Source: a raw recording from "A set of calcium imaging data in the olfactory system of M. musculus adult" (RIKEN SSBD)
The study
The authors use two-photon GCaMP imaging in living adult mice to record sensory neurons, their axon terminals in olfactory bulb glomeruli, and mitral/tufted cells, comparing activity during nasal airflow (natural breathing, artificial sniffing or continuous flow) and during odors at several dilutions.

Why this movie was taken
It is one of a series of short scans of the dorsal bulb in an anesthetized mouse, recording ongoing activity with no odor listed. GCaMP3 (brighter when calcium rises) reports mitral/tufted cell dendrites in glomeruli. Both panels show the same 509 x 56 µm strip, 0.66 µm per pixel before 3x enlargement. Top: fluorescence in gray, lightly smoothed. Bottom: dF/F against the mean of the whole movie, 5 µm blur: black no change, red +12%, yellow +32%, white +60% or more, blue -10%, cyan -20%. There are 120 frames, 0.061 s apart, from 0.0 to 7.3 s. Sniff times, breathing mode and airflow are not given for this file. Motion and bleaching are not corrected and the detector offset is not subtracted, so drift, movement or noise can appear as colour. No glomerulus or cell is labelled.

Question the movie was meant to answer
Without a listed odor, does calcium in mitral/tufted cell dendrites change over time, and if so where and with what timing?

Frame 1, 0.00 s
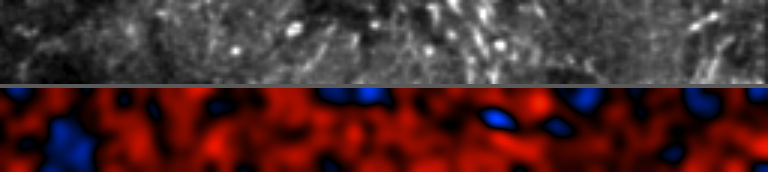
This strip crosses the input layer of the dorsal olfactory bulb, where mitral and tufted cells send apical dendrites into glomeruli. In each glomerulus, axons of sensory neurons expressing one receptor type release glutamate onto dendritic tufts, while periglomerular and short-axon cells add inhibition. Depolarized tufts admit calcium through voltage-gated channels and NMDA receptors, and GCaMP3 reports it, lagging spikes by tens to hundreds of milliseconds. Other work shows that bulb output can follow breathing without added odor, because many sensory neurons respond to airflow pressure as well as to odorants, and that mitral/tufted cells also fire spontaneously. The recording asks whether such ongoing activity appears here, and whether glomeruli share its timing.

At the start, the dendrites have resting GCaMP3 fluorescence: bright puncta and slender oblique processes, probably dendrites cut at various angles, stand out from a hazier neuropil that may include tufts. Most of the strip sits modestly above its movie-long mean, with scattered patches below it, and no compact, glomerulus-sized domain is strongly active. This broad elevation could be the tail of a shared, weak calcium rise, but early fluorescence before bleaching, or noise, would look similar; one frame cannot separate them.

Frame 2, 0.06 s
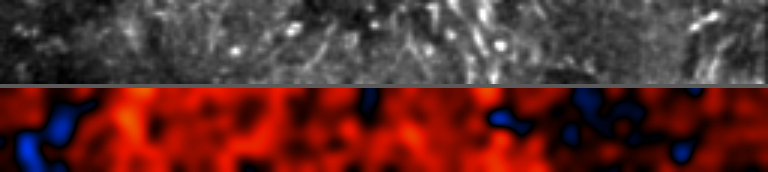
Calcium may be starting to rise together in mitral/tufted dendrites across several glomeruli. Over one 61-ms frame, GCaMP3 fluorescence climbs further above its mean through roughly 300 µm of neuropil, most strongly in a narrow patch toward one end that reaches about +20%. The far third of the strip instead sits near its mean. Bleaching can only dim the reporter, so it cannot explain this increase, though it may still contribute to the high starting level. The unevenness also makes a pure decaying tail less likely.

If the rise is neural, a shared input such as airflow-driven receptor axons could depolarize many tufts at once, with their strength differing between glomeruli; external tufted cells often amplify such input. GCaMP3's slow onset would allow a partial rise in one frame. The bright processes barely shift sideways, but a small change in focal depth or frame-to-frame noise remains possible, so the signal must persist to count as activity.

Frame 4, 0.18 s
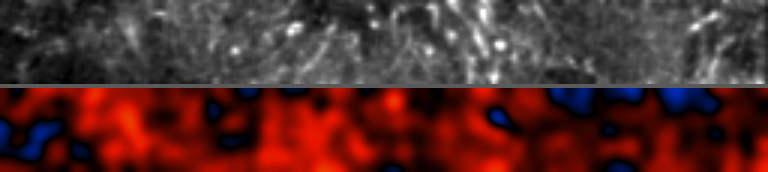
The shared calcium rise in the mitral/tufted dendrites peaks at 0.06–0.12 s and is already subsiding in part of the neuropil. Around mid-strip, fluorescence averaged over about 65 µm drops from about +7.5% at its peak to +4% at 0.18 s, and the near third drops similarly from about +8%. Each area moves as a block, so independent noise cannot account for most of it. The speed does not exclude calcium: purified GCaMP3 loses calcium with a half-time of about 130 ms at 37 °C [PMC4630588]. A brief input, perhaps one breath's airflow, could produce such a pulse.

The dendrites just short of mid-strip behave differently. Their fluorescence keeps climbing to about +8%, so not all tufts follow the same time course; separate glomeruli with different receptor inputs could explain that. The narrow patch eases from about +11% to +9% over a hazy bright process. A small deficit persists beside a bright punctum, where one thin process may be dimmer than its movie-long average. The far third stays near or slightly above its mean. No rhythm can be judged yet.

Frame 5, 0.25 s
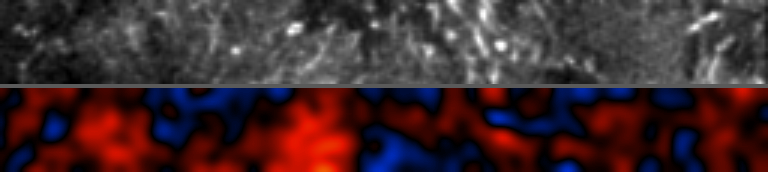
Calcium elevation is now confined to fewer mitral/tufted dendrites. Most of the neuropil has fallen to near its mean, but a domain just short of mid-strip, about 55 µm across and already raised at 0.18 s, holds at about +7% on average, with parts near +12–15%. That is within the size range of a glomerulus (the median effective diameter in mice is about 78 µm [PMC12686850]), so it could be one glomerulus whose tufts share receptor-axon input and stay depolarized together. Its edge is sharp: the mid-strip neuropil beside it drops from about +4% to its mean, with patches near -10%. No glomerular border is visible in the resting fluorescence to confirm this.

The narrow patch has weakened to about +5% on average and lost its oblique shape, so it is less convincing as a lasting dendritic signal. The losses on both sides of the domain continue a decline that began at 0.06–0.12 s. They look like the end of one shared pulse rather than frame-to-frame noise, because the areas fall as blocks while the domain between them does not. A slight focus shift remains possible.

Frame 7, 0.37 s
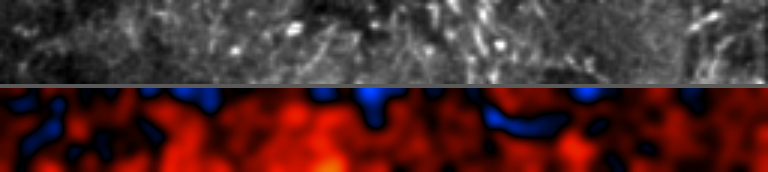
Calcium stays raised in the mitral/tufted dendrites just short of mid-strip, which have now been well above their mean since the start. The signal barely dips at 0.31 s (about +7%), then returns to about +8% on average, with a spot near +20% at the strip edge. This persistence fits sustained depolarization of one glomerulus's tufts better than single-frame noise.

The dendrites on both sides behave differently. The near third and mid-strip both bottom out near -1% at 0.31 s and rebound together to about +3–4% in one frame, so a second shared pulse seems to be starting about 300 ms after the first peaked. Two territories that dip and recover together, separated by one that does not, are hard to obtain by moving the whole plane. The edge noted at 0.25 s may therefore divide differently timed tufts, even though it is less obvious while both sides are raised. A shared excitatory input such as airflow-driven receptor axons could drive the outer two; brain pulsation is not excluded. The narrow patch fades to near its mean while its neighbours brighten, so it was not a lasting signal. The deficit beside the bright punctum persists.

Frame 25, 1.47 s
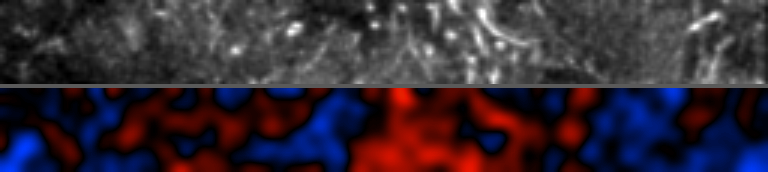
Mitral/tufted dendrites on either side of the earlier domain now pulse repeatedly. The second pulse, already rising at 0.37 s, peaks at 0.49 s as the broadest elevation so far, about +6–9% from the near third to past mid-strip. Further rises follow at about 0.74–0.80, 1.17 and 1.47 s. The mid-strip rise in the last frame therefore belongs to a series with intervals of roughly 0.3–0.4 s. Breathing in anesthetized rodents commonly runs at 2–4 Hz [PMC7378796], so airflow-driven receptor input is a good candidate; breathing movement could share that timing.

The tufts just short of mid-strip do not join each early pulse. They hold near +8% until 0.49 s, lose most of it by 0.61 s, and are slightly below their mean by 1.41–1.47 s. If this was one glomerulus's activity, it outlasted a single pulse.

A curved process just past mid-strip brightens gradually from about 0.6 s, reaching half its contrast near 1.0 s along some 30 µm at once, and explains the earlier deficit. Its stem and neighbours stay sharp and in place. A focus change would have to affect this branch almost alone; a sustained calcium rise in one dendrite is the other possibility. Peak fluorescence also declines over these pulses, through lower calcium, bleaching or both.

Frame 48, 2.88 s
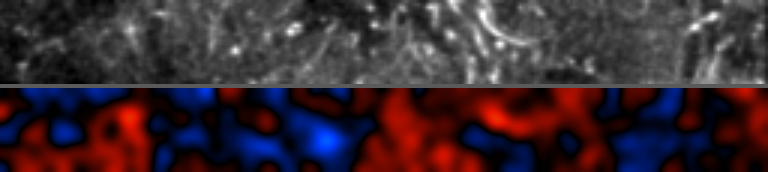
Mitral/tufted dendrites around mid-strip keep pulsing at a regular rate. After 1.47 s their fluorescence peaks again near 1.84, 2.21, 2.52 and 2.88 s, falling below its mean between peaks. Counting from the first frames, the mean interval is about 0.35 s, or 2.8 per second. The last cycle is deep: the neuropil averages about 6% below its mean at 2.76 s, with patches near -15%, then climbs to about +5% by 2.88 s. That is fast on the way up, but within GCaMP3's reach if a brief burst follows each breath. The near third joins most cycles, strongly at 2.21–2.27 s and hardly at 2.52 s, so glomeruli appear to share a clock without sharing strength.

Sniff-locked activity without odor is common in anesthetized mice, especially in tufted cells [PMC7378796], and fits this pattern. Breathing-linked movement would have the same rate, but the curved process is a built-in check. Its contrast against its surroundings stays steady through these cycles, so the focus is not swinging in and out with each pulse. Its own lasting brightness is thus a separate, slower change. The rise toward the near end appears mainly in the last two frames.

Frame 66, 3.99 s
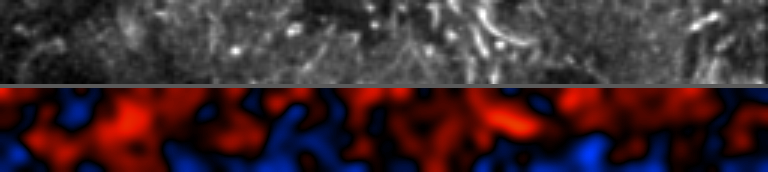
The mitral/tufted dendrites pulse three more times, near 3.25, 3.62 and 3.99 s, keeping the interval of about 0.37 s. In the last cycle the neuropil from the near third through mid-strip sinks to about 4–5% below its mean on average by 3.81–3.86 s and recovers within about 120 ms. The regular repetition strengthens the case for breath-driven input, although no breathing trace confirms it.

The strength of each pulse differs between territories. Dendrites from past mid-strip toward the far end, across about 70 µm, rise from -2% at 3.13 s to about +5% at 3.31–3.37 s, and sink back only by about 3.7 s. Meanwhile the near third drops to about -4% at 3.44 s. This longer response in one territory, perhaps one or two glomeruli, is not a strip-wide brightness change. Inhibition from periglomerular or short-axon cells could help make responses unequal, but is not reported here. At 3.99 s the largest rise lies in a patch nearer the near end, above +10% in places, while mid-strip recovers more weakly.

The curved process keeps a steady contrast through every pulse, as it would if the focal plane were holding still at this rhythm.

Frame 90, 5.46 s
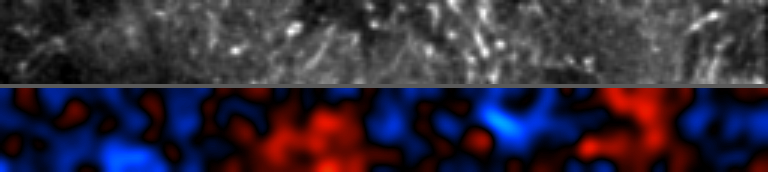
Mitral/tufted dendrites between mid-strip and the far end now give a separate candidate for one glomerulus's activity. Their fluorescence is near its mean at 5.09 s, climbs across a band about 45–50 µm wide to average +8% by 5.21 s, with spots above +15%, eases to +3% by 5.34–5.40 s and strengthens to +5% at 5.46 s. A smaller rise, about +4%, crossed the same area at 4.48–4.54 s. Elevation for roughly 300 ms in one place suits GCaMP3 after a burst, perhaps driven by receptor axons, better than noise does. The surrounding neuropil is mostly below its mean, so this is not a strip-wide rise.

Mid-strip dendrites meanwhile keep their own rhythm, with weaker peaks near 4.29, 4.66, 5.03 and 5.34–5.40 s. The band's event does not follow that beat, so neighbouring tufts can be driven at different times.

The curved process fades along its whole length at once, to half contrast by about 4.6 s, and is nearly gone by 4.9 s; the deficit of 15–20% marks its absence. Its neighbours remain sharp and in place. That fits the end of a lasting calcium rise in one branch, or a local shift of that branch out of focus, better than a change of the whole plane.

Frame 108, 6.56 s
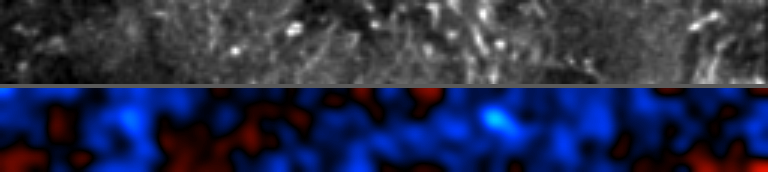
Mitral/tufted dendrites from mid-strip to about 390 µm along the strip fall together in the deepest trough of this interval. Their fluorescence averages 7–9% below its mean at 5.89 s, recovers by 6.07–6.13 s, and stops changing abruptly toward both the near third and the far band, which stay within about 1% of their means. A loss confined between such edges suits territories of tufts that lose drive together, for example through a weak breath or inhibition, better than strip-wide dimming. The curved process remains missing within this area and deepens the apparent loss only locally.

The mid-strip rhythm continues around it, with peaks near 5.71, 6.13 and 6.44 s. At 6.44 s the near third also reaches about +2% on average, with patches above +10%; mid-strip is back at about -3% by 6.56 s. This fall of about 120 ms resembles earlier cycles and is close to GCaMP3's clearing time at body temperature.

The band toward the far end returns to near its mean by about 5.65–5.8 s, roughly half a second after its rise began, and shows no clear repeat. It therefore fits a brief event separate from the rhythm. Generally lower fluorescence than at the start fits bleaching or slow drift as well as lower calcium.

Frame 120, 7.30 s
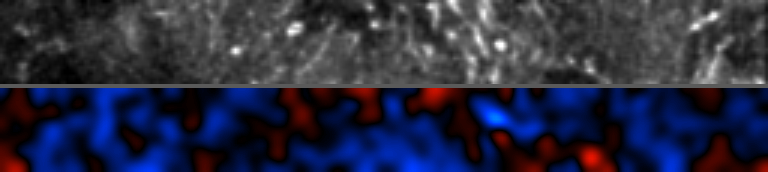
Mitral/tufted dendrites around mid-strip finish with two more pulses, at about 6.81 and 7.12–7.18 s. The first is mostly local: mid-strip reaches about +3% while the near third stays below its mean. The second is shared. Neuropil from the near third to past mid-strip averages about 6% below its mean at 6.93–6.99 s, rises by 7.12 s to about +1–2% on average, with broad patches near +10%, and is fading again by 7.24–7.30 s. The one-frame lead just past mid-strip is too short to establish spread.

This completes about 21 mid-strip pulses in 7.3 s, one every 0.36 s on average. Such regularity, at a rate usual for breathing in anesthetized rodents [PMC7378796], makes airflow-locked calcium the best reading. The rhythm is strong in the near third and mid-strip, weak between them and nearly absent in the band toward the far end. Sideways movement has a component at this rhythm, but only about 0.1 µm, and cannot easily make such blocks. Small breathing-linked depth movement is not fully excluded. The deficit of the missing process looks shallower when the neuropil around it brightens, without the process reappearing. A spot over small bright puncta past mid-strip outlasts the rise, perhaps local dendritic calcium. The far-end band does not reactivate.

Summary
Mitral and tufted cells extend dendritic tufts into glomeruli, where sensory axons release glutamate and local interneurons shape the response. Depolarization admits calcium, which GCaMP3 reports with a lag. Here the dendrites pulse about 21 times in 7.3 s, once every 0.36 s (2.8 per second), with territory averages mostly within 8% of their mean. The pulses are strong around mid-strip and in the near third, weaker just past mid-strip, and nearly absent in a band toward the far end. Other events break the shared beat: tufts just short of mid-strip stay raised until about 0.5 s; a territory past mid-strip stays raised from about 3.2 to 3.7 s; the far-end band rises alone at 5.15–5.6 s; and mid-strip with its far neighbour sinks deeply at 5.9 s. A curved process past mid-strip brightens to half contrast at 1.0 s and fades by 4.6 s, while nearby structures stay sharp and in place. Generally lower late fluorescence fits bleaching or drift as well as lower calcium.

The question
Yes for fluorescence, and probably for calcium. Without a listed odor, dendritic GCaMP3 signal varies regularly over time. The near third (about 80–190 µm along the strip) and mid-strip (about 245–310 µm) rise together within about one frame; the roughly 40 µm between them follows weakly, and the band at 405–450 µm follows its own timing. Each mid-strip pulse rises in about 120 ms and falls in about 180 ms, compatible with GCaMP3's half-time of about 130 ms at 37 °C [PMC4630588]. The rate matches the 2–4 Hz breathing usual in anesthetized rodents, and tufted cells often lock to sniffs without odor [PMC7378796]. Edged territories, sideways movement of only about 0.1 µm at this rhythm and the steady contrast of the curved process argue against movement as the main cause. In another strip of this series, a compact glomerulus about 70 µm wide pulses at 2.7 per second beside neighbours that do not. Without a breathing record, the link to airflow remains an inference, and small depth movements are not fully excluded.

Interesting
1. Glomerular territories share one clock but not one strength, and the tufts between two strongly pulsing areas barely follow. Different airflow sensitivity of their receptor axons, or different local inhibition, could cause this. Confidence is moderate to high for the rhythm, moderate for its neural origin. Record respiration and a calcium-insensitive red marker, then compare with the nostril blocked or constant airflow.

2. The far-end band rises at 5.15–5.6 s off the beat, after a smaller rise near 4.5 s, while its surroundings stay mostly low. One glomerulus's tufts may have fired together without their neighbours. Confidence is moderate. Map glomeruli with odors, repeat longer recordings, and block glutamate receptors.

3. The curved process brightens along some 30 µm at once and stays bright for about 3.6 s, while almost nothing else changes. A lasting calcium plateau in one dendrite, or a local shift of one flat-lying branch into focus, could do this; a shift of the whole plane is less likely. Confidence between the first two is low. Fast volumetric imaging with a structural marker would separate them.

